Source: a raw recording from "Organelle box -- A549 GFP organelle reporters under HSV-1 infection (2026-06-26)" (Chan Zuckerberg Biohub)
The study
A collection of live A549 human lung adenocarcinoma cells, each well carrying one GFP-tagged organelle marker, uninfected or given mCherry-tagged herpes simplex virus 1 (HSV-1) at MOI 3. It was made to film many organelles under the same conditions; nobody chose this field for what it shows.

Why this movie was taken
It is one of 32 virus-treated fields with the H2BC21 marker (wells B2, C2); 9 uninfected fields (well A2) are the control. Top left: GFP-tagged H2BC21 (chromatin), a maximum projection that may not span the cells' whole depth. Top right: label-free phase, one plane. Bottom left: the virus's mCherry, which fills infected cells, one plane. Bottom right: Hoechst (DNA), one plane. Spinning-disk confocal, 0.352 µm per pixel. Seven frames, at 0, 3, 6, 9, 12, 15 and 18 h after virus was added. Cells can move, divide or detach unseen between frames. Fluorescence is shown at gamma 0.7 with fixed contrast and can saturate; bleaching, drift and focus are uncorrected. Fields of one well may overlap and are not independent replicates.

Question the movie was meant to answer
Do the chromatin marker, DNA stain, cell shape and viral mCherry signal change over 18 h after HSV-1 is added, and if so when and in which cells?

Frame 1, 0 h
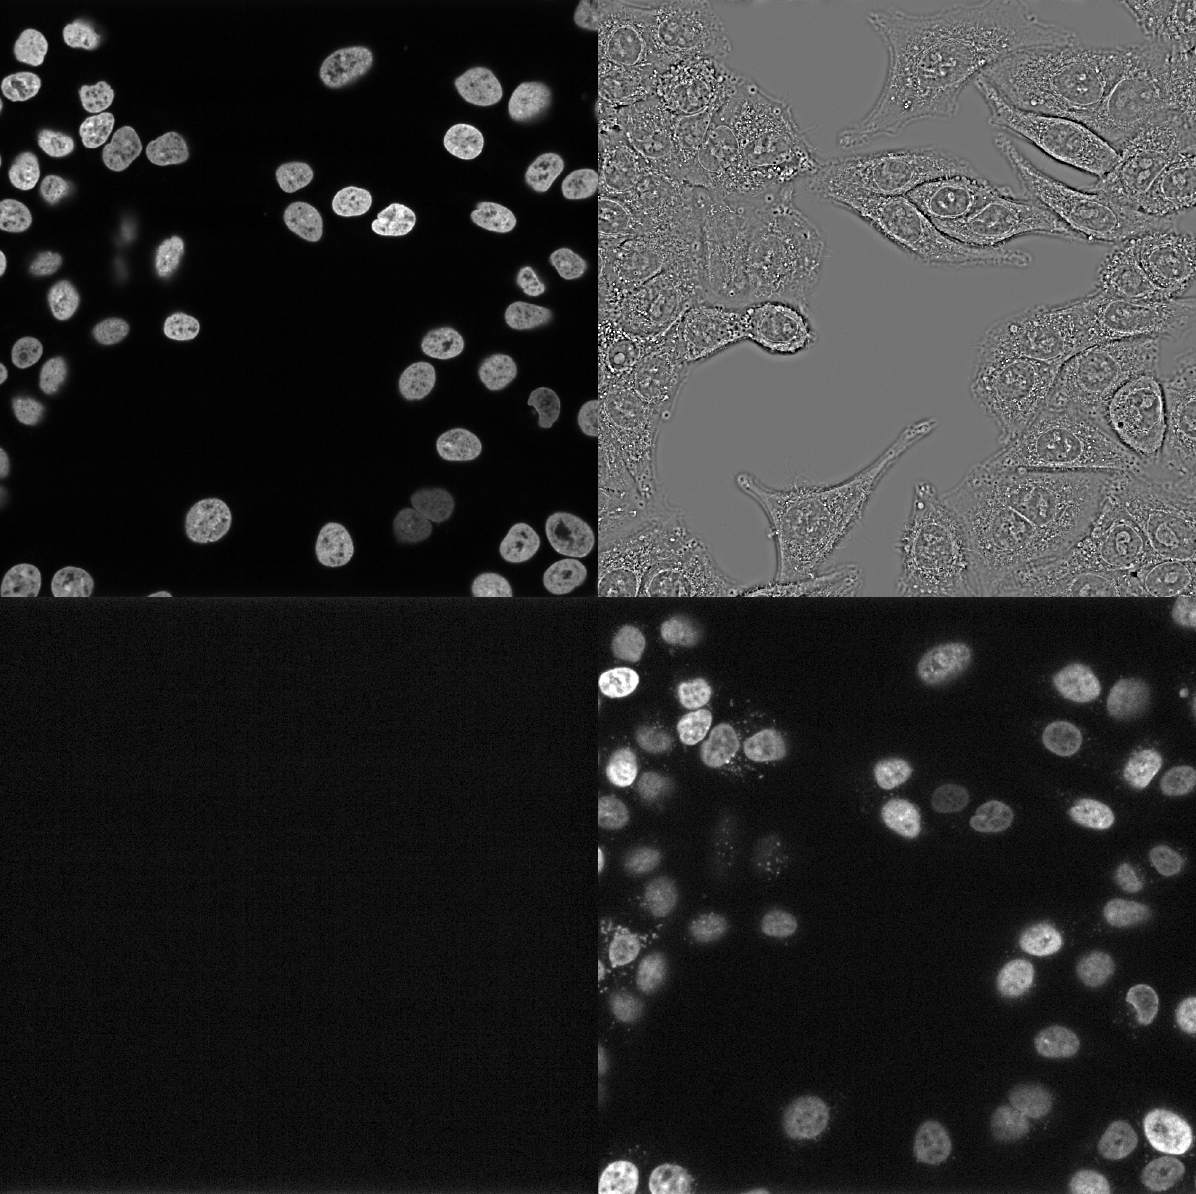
These A549 cells are lung epithelial tumour cells in interphase, with their genomes open for transcription and not yet visibly altered by virus. GFP-H2BC21 is a core histone built into nucleosomes, so it maps the host chromatin: it fills each oval nucleus with a fine mottle, and the dark holes are mostly nucleoli, which phase shows as dense bodies. Hoechst binds DNA directly and outlines the same nuclei. The two signals need not match in strength, and two of the brightest H2B nuclei in the central cluster are dim in Hoechst, so reporter level and dye uptake or focus vary between cells. Hoechst specks outside some nuclei are probably dye in vesicles or debris.

The cells form spread, adherent islands around open substrate, some with long protrusions; one cell at an island edge is rounded, and one nucleus is indented, both before infection could explain it.

From other work, HSV-1 capsids dock at nuclear pores and release DNA, which is transcribed and replicated in nuclear compartments that push host chromatin to the rim. At MOI 3, about 95% of cells should receive virus if it distributes randomly. No cell shows mCherry yet, as expected before viral gene expression; this cannot show which cells virus has reached.

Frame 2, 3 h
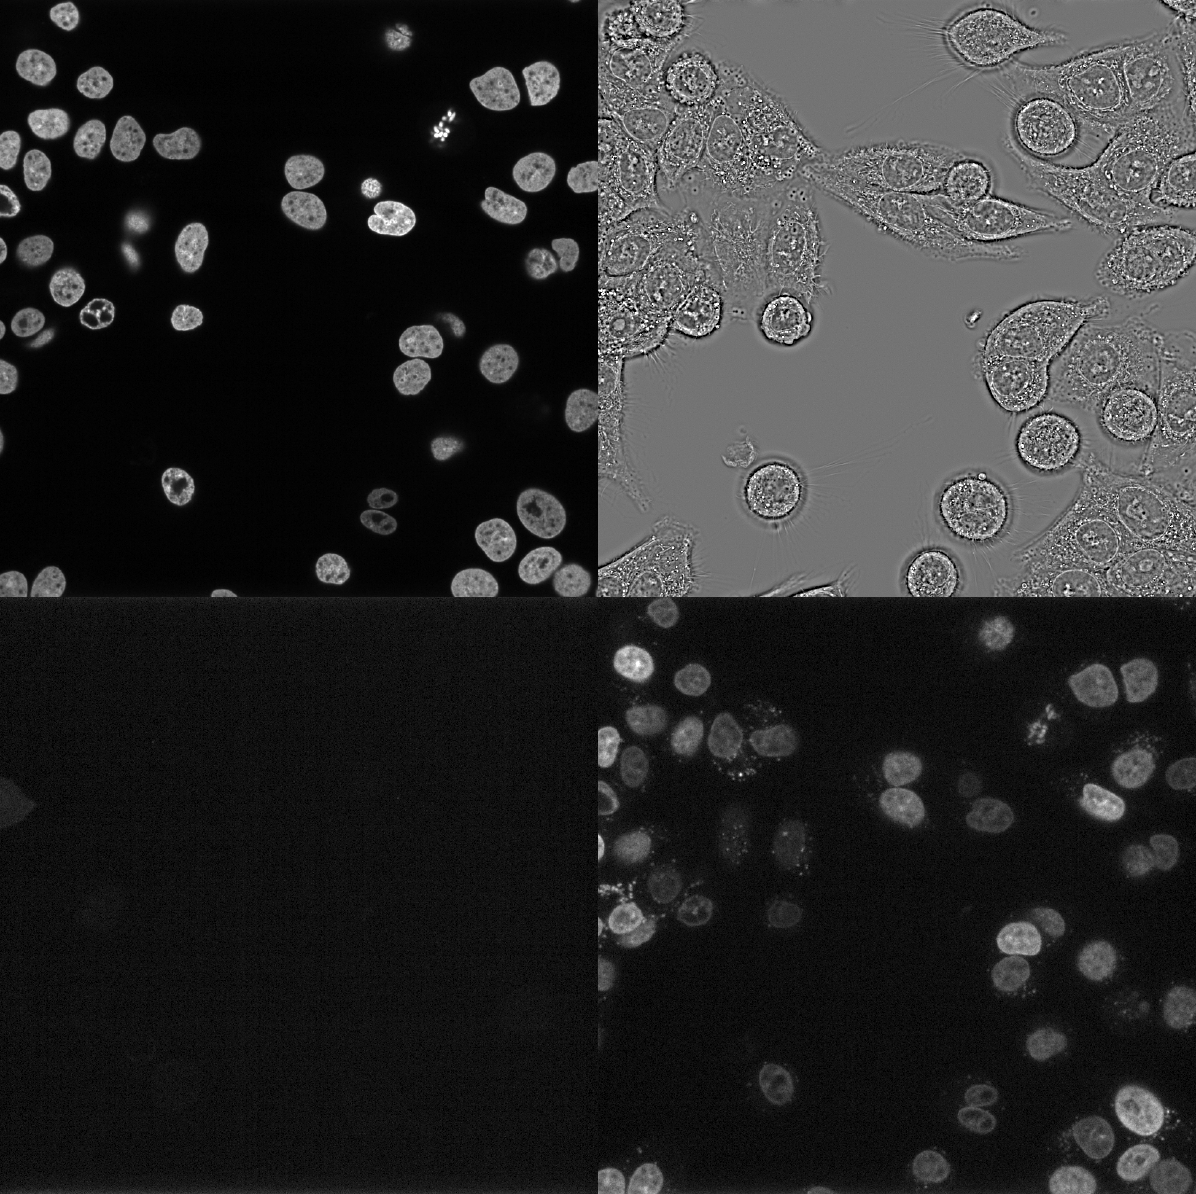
Infection is becoming visible, and unevenly. A cell at the left edge now shows weak mCherry, so viral genes are being expressed there, and a rounded cell in the left island is barely above background. Both have H2B chromatin pushed into a rim around dark voids, with strands crossing the second nucleus. These voids are probably viral replication compartments, though no viral DNA or protein is marked here.

Many cells have pulled in their edges and rounded up, leaving thin retraction fibres, including the spread triangular cell. Its nucleus has shrunk around a dark centre and its mCherry is only a trace above background. The nearby paired nuclei are also smaller and hollowed, with no detectable reporter, so shape and chromatin can change before the reporter shows. Uninfected wells imaged on the same schedule stay spread and cover slightly more substrate over these 3 h, with only mitotic cells rounding. Imaging alone therefore does not explain the rounding, and an early effect of the inoculum on adhesion and cytoskeleton is likely.

One rounded cell holds bright chromatin clumps, also Hoechst-positive: probably mitosis, though death-related condensation is possible. A central nucleus has contracted into a small, granular ball, in a cell with a similar trace of mCherry. Most other nuclei keep their interphase mottle.

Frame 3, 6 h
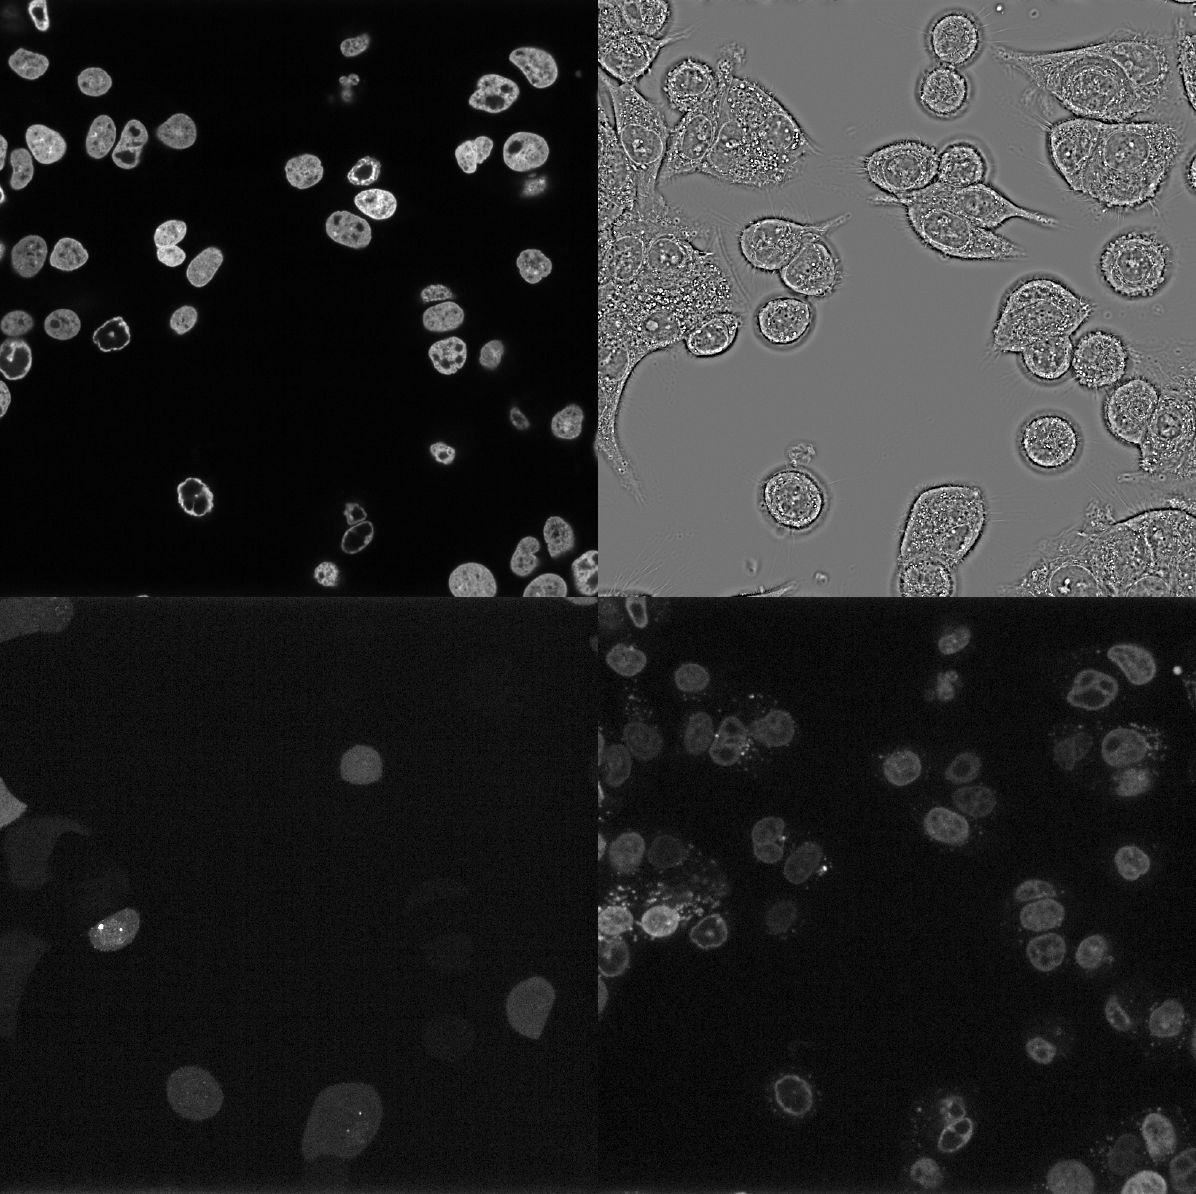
Infection has moved into stronger viral gene expression in a subset of cells, and host chromatin is being reorganised in most of those cells. mCherry now fills the former triangular cell, the left-island cell, the cell with paired nuclei and the central cell whose nucleus had contracted. Their H2B chromatin forms thin rims or hollow, clumped shells; Hoechst follows the rims, so host DNA is displaced along with the histone. The triangular cell's nucleus is slightly larger than at 3 h, probably as replication compartments enlarge and merge.

The voids preceded clear mCherry in the triangular and paired-nucleus cells, supporting the earlier suggestion. Several other nuclei now have enlarged voids with faint or no reporter, probably at an earlier stage. The order is not fixed, however: one spread left-island cell has clear mCherry around a nucleus that is still mottled.

Rounding is more widespread, but within this field it is not a reliable guide to infection: some mCherry-positive left-island cells remain spread. The bright puncta in one cell are unexplained. The clumped-chromatin cell cannot be traced with certainty, but a cell with two small touching nuclei, bright in H2B and dim in Hoechst, now lies close to its position, so it may have left mitosis rather than died.

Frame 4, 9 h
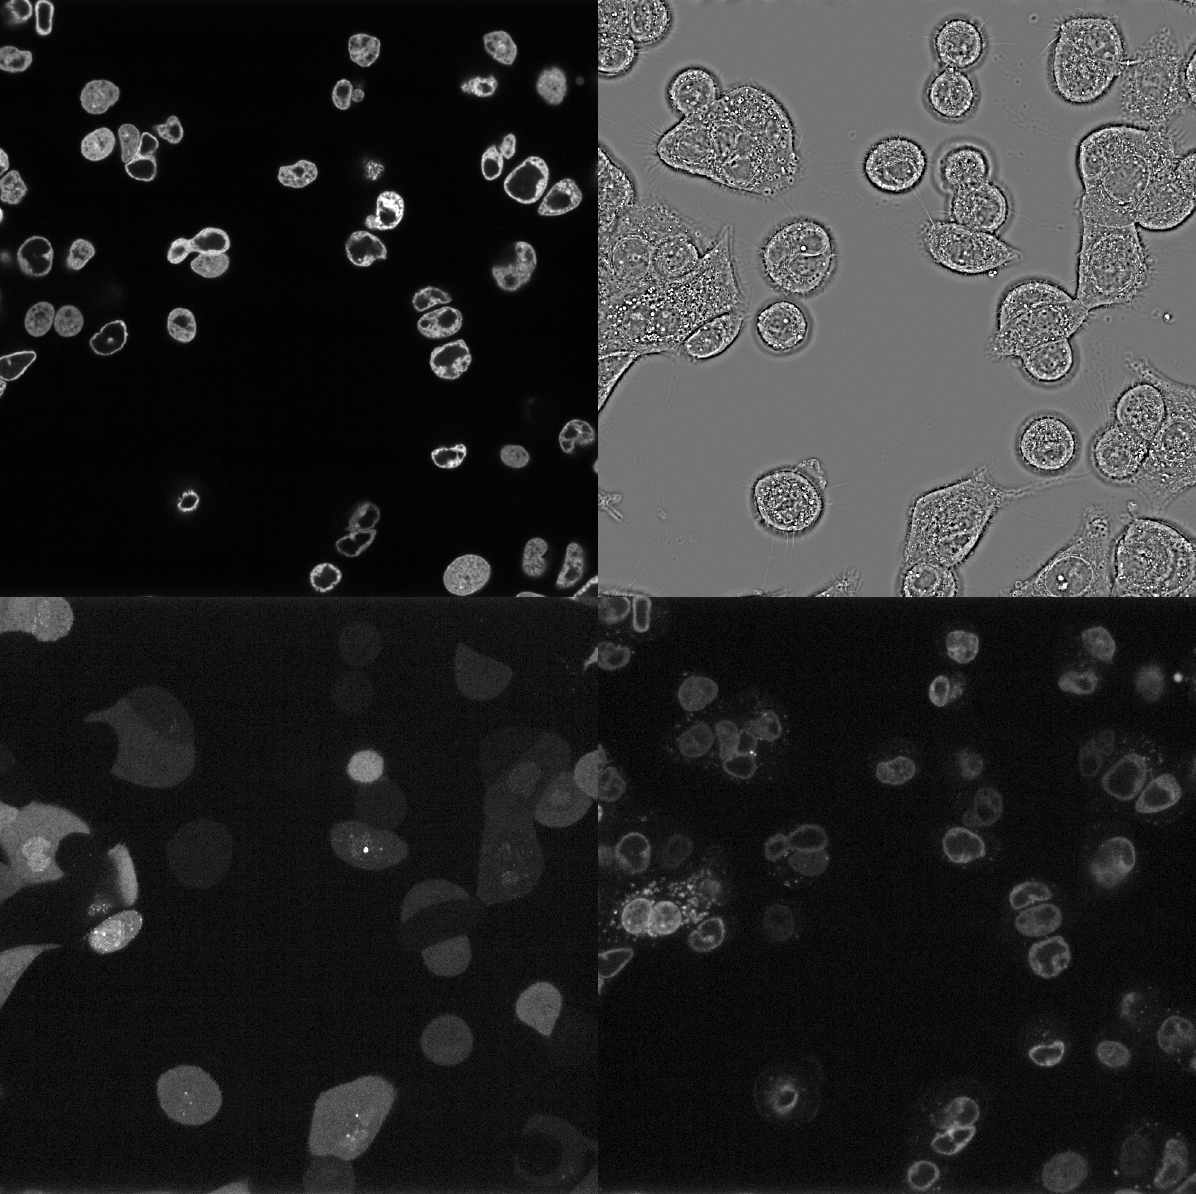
Infection has spread from a minority of cells to most of the field, probably because slower cells from the same inoculum are reaching detectable viral expression; in other cells infected with an mCherry-expressing HSV-1, reporter onset within one culture also varied by more than 3 h (PMC5671993). Timing alone cannot rule out later spread. In the stacked trio of nuclei, where voids were small or absent at 6 h, H2B chromatin now frames large voids as mCherry rises. Hoechst again follows the rims, consistent with growing replication compartments displacing host DNA. The middle cell had no detectable reporter at 6 h and is still only faint although its nucleus has opened, so voids can run ahead of reporter. The left-island cell that was mottled despite clear reporter at 6 h shows the other order: it is now hollow, and mCherry is brighter in its nucleus than in its cytoplasm.

The former triangular cell's nucleus now appears as a small ring, and the central cell's as a speckled patch despite strong mCherry. These nuclei may be collapsing, or rounding may have moved them partly outside the imaged depth. Two neighbouring cells now look like one round cell with clustered nuclei: possibly virus-induced fusion, though overlap remains possible.

The paired-nucleus cell has re-extended a process, so rounding is not one-way. A few nuclei keep interphase mottle with little reporter.

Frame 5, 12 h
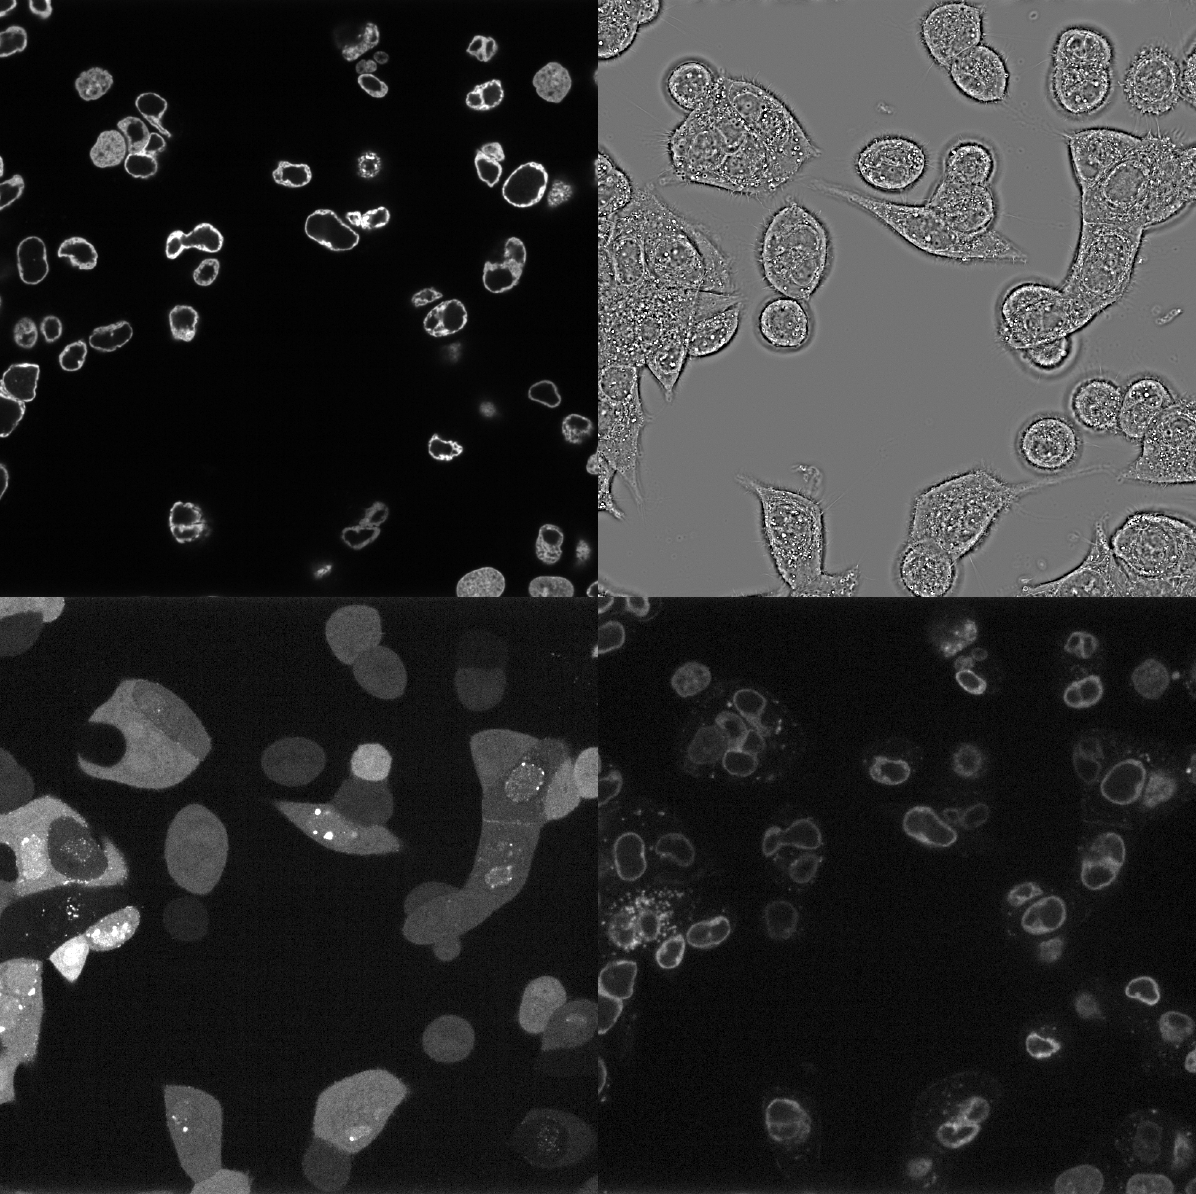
Infection has advanced into a stage in which most infected nuclei have lost much of their central host chromatin, though not all to the same degree. In many, H2B mottle and strands have given way to thin rims around single large voids, which Hoechst follows, probably because replication compartments have merged; others, including the former triangular cell's nucleus, still hold two voids divided by a chromatin band. About half of the well-separated nuclei, uninfected-looking ones included, now have less than half as much H2B signal in the core as at the rim, against about a third at 9 h. Reporter is still rising, and bright mCherry puncta have enlarged or appeared in several cells, some around nuclei; they may be protein aggregates or vesicles.

Two upper-left cells without detectable mCherry keep mottled nuclei, tying this remodelling to infection. In the left-island cell with many Hoechst specks, however, the paired nuclei have shrunk and begun to hollow with little diffuse reporter.

The former triangular cell has re-spread and its nucleus looks larger again, so its small ring at 9 h was probably a rounding or depth effect, not collapse. The central spindle cell has also elongated. The cell with clustered nuclei shows even mCherry within one outline, which supports fusion without proving it.

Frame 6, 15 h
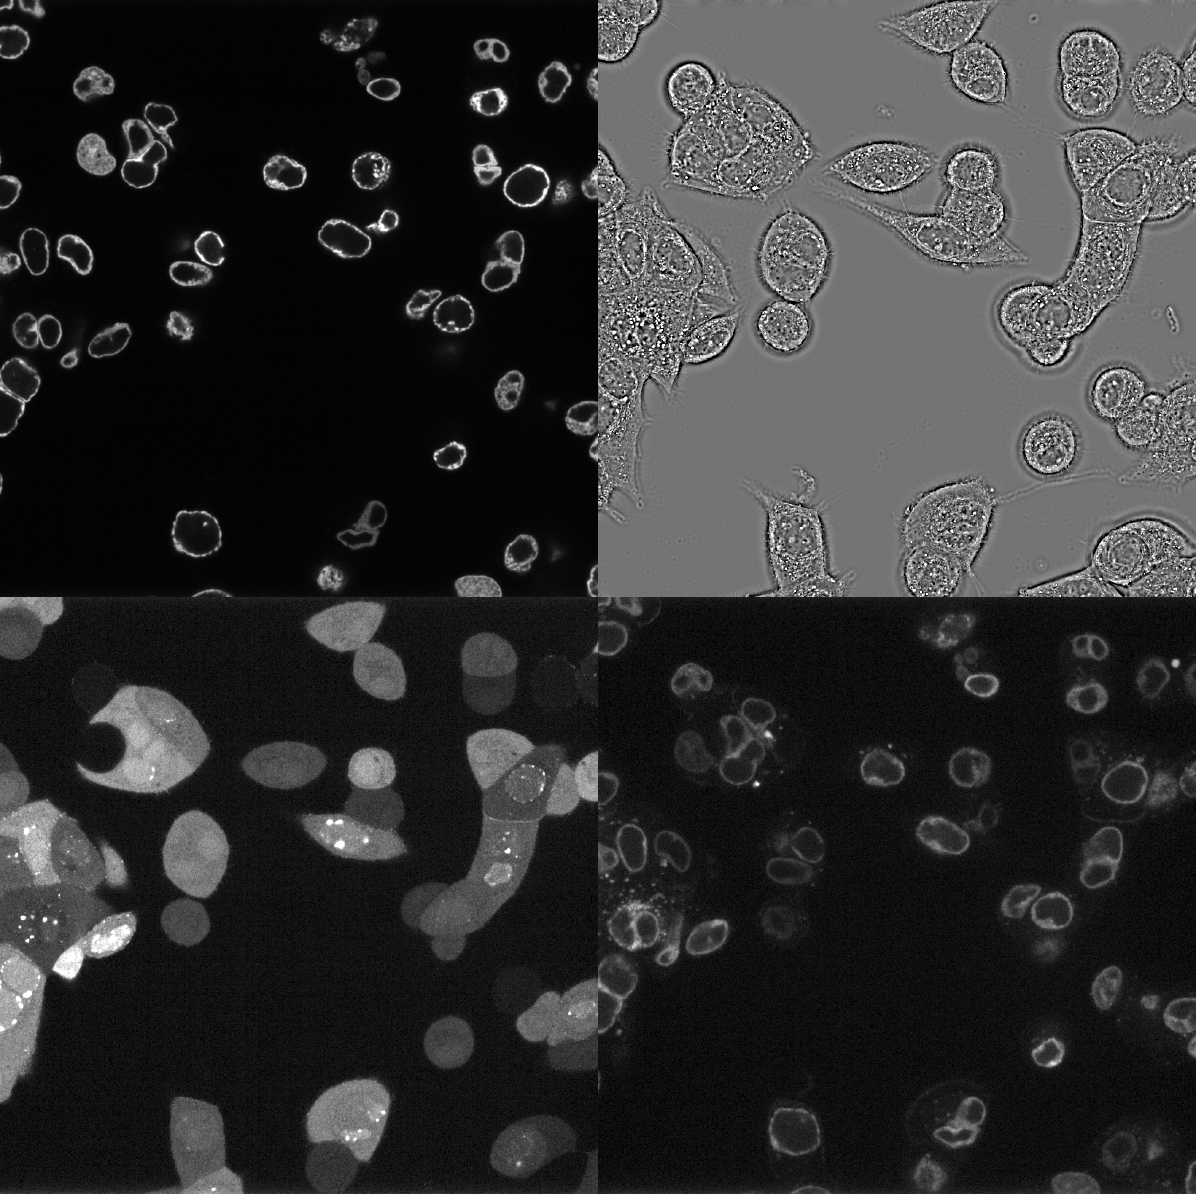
Late-starting cells are now entering the same programme as the rest. In the rounded cell at the upper-left island's edge, chromatin that was mottled at 12 h has opened into voids in both H2B and Hoechst as faint mCherry appears; a mottled nucleus near the upper-right edge has become a rim in the same way. The speckled left-island cell now has clear diffuse mCherry around two hollow nuclei, so its hollowing at 12 h probably was an early stage of infection. One neighbouring nucleus still has its mottle and no detectable reporter.

In advanced cells, the chromatin band crossing one lower nucleus has gone, leaving a larger single ring, consistent with compartments merging. mCherry now exceeds cytoplasmic levels in several upper-left nuclei, probably because the reporter enters and accumulates in these emptied interiors.

Two infected rounded cells have stretched into spindles, so they still adhere and remodel their cytoskeleton. One round cell's nucleus has shrunk to a small speckled patch, through collapse or a depth change.

